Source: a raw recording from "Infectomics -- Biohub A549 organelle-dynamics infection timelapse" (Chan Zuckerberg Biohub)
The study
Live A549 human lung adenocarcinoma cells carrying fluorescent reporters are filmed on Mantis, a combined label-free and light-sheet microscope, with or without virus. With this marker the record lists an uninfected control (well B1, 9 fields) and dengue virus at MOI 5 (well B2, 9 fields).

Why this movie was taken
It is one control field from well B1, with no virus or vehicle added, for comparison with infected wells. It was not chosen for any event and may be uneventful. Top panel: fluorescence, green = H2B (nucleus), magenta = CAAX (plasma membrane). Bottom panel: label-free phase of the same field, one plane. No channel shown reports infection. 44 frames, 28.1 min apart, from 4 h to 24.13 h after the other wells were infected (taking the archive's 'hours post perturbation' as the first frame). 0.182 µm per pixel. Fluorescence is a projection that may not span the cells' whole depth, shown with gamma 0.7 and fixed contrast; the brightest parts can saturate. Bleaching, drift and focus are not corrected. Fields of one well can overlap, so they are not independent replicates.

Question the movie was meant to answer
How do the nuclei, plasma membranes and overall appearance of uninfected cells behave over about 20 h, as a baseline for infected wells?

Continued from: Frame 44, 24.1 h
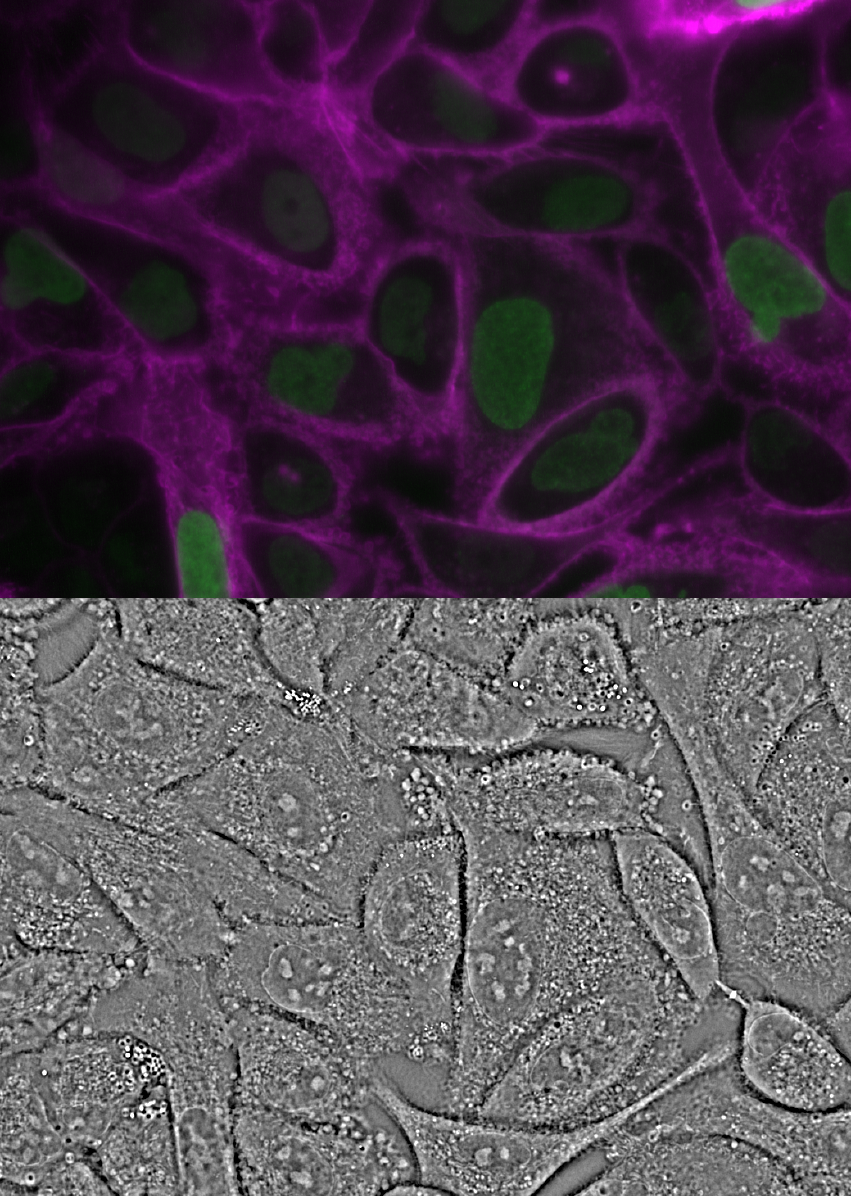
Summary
These uninfected A549 cells turned a patchy epithelial layer into a nearly continuous one by spreading, migrating and dividing. Open substrate fell from about a fifth of the field at 4.0 h to about 5% at 14.3 h and under 1% by 16.2 h. Protrusions repeatedly advanced and withdrew, probably through actin assembly and actomyosin contraction. From 7.7 to 11.0 h one cell entered between two paired cells, front first and nucleus following, then settled.

Condensed chromosomes or clear daughters identify eight mitoses: the left cell (4.0–4.9 h), then seven after 17 h: the lower cell and the neighbour below it (17.1–18.0 h), a left-edge cell (18.5–20.4 h), an upper-right cell (19.0–19.9 h), a lower-left cell (20.4–21.3 h), the broad cell (20.9–22.3 h) and the right partner of the original pair (from 21.8 h, its daughters still joined by a probable midbody bridge at 24.1 h). The upper-middle cell probably divided too. Daughters usually re-spread within an hour, although some stayed ovoid longer. Some interphase nuclei were waisted and later smoothed, while others stayed lobed. CAAX-rich bodies, probably endosomal or macropinocytic, appeared, changed in number and sometimes persisted for hours.

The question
The movie answers it partly. Uninfected nuclei can be oval or deeply lobed (4.0 h), dumbbell-shaped (5.9–6.3 h, in a new daughter) or mitotic (4.0 h and repeatedly after 17 h). Plasma membranes change from spiky free margins (4.0 h) to mostly cell-cell borders (24.1 h), and cells often carry CAAX bodies (11.0, 17.6 h). In phase, cells stay largely flat, with nucleoli and variable granules; rounding is transient and mostly mitotic. No clear death occurs here, but in another control field of the same well one cell blebs at 12.4 h and breaks up within half an hour. None of these features, including an isolated death, would therefore indicate dengue alone. Fields of one well are not independent, so rates and variation between wells remain unknown. H2B intensity is a poor baseline: it fell about fourfold in the lower cell's nucleus by 11.0 h and dropped in parallel in neighbours, as bleaching would cause; depth also varies.

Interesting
1. CAAX bodies entered only one visible daughter of the lower cell (17.6–19.9 h). A large compartment may be inherited unequally, as recycling endosomes are in a neuroblastoma line (PMC13475681). Confidence is moderate for the asymmetry, since the other daughter's bodies could lie outside the imaged depth, and low for identity. Full-depth imaging with dextran uptake and Rab5, Rab7, Rab11 or LAMP1 markers would test both.

2. Nuclear lobing can begin at division and last. A daughter of the first division had an irregular nucleus by 5.4 h and a dumbbell by 5.9 h, and kept a lobed nucleus to 24.1 h; a daughter of the broad cell became lobed by 22.7 h. The bright lower-right cell also stayed lobed throughout, whereas the right partner's waisted nucleus became smooth before it divided. Persistent lobing may reflect envelope re-formation, lamina or ploidy, and transient lobing external force. I am confident of the shapes, not the causes. Lamin A/C and DNA-content measurements, plus myosin inhibition, would separate these.

3. A many-lobed, bright nucleus moved about 42 µm from 14.3 to 17.6 h, then stopped. From 18.0 h to at least 23.2 h an H2B piece about 2 µm wide lay apart from it in the same cell. It cannot be traced to the pieces seen at 10.6–11.0 h, the larger of which joined the nucleus. A micronucleus is likely, with moderate confidence; in HeLa cells most persist for long periods (PMC7502055). The control cell that died elsewhere also had a many-lobed nucleus and a separate piece, a single coincidence that suggests asking whether such nuclei predict death. Three-dimensional imaging would exclude a bridge, and lamin, cGAS and centromere staining would test its origin and integrity.

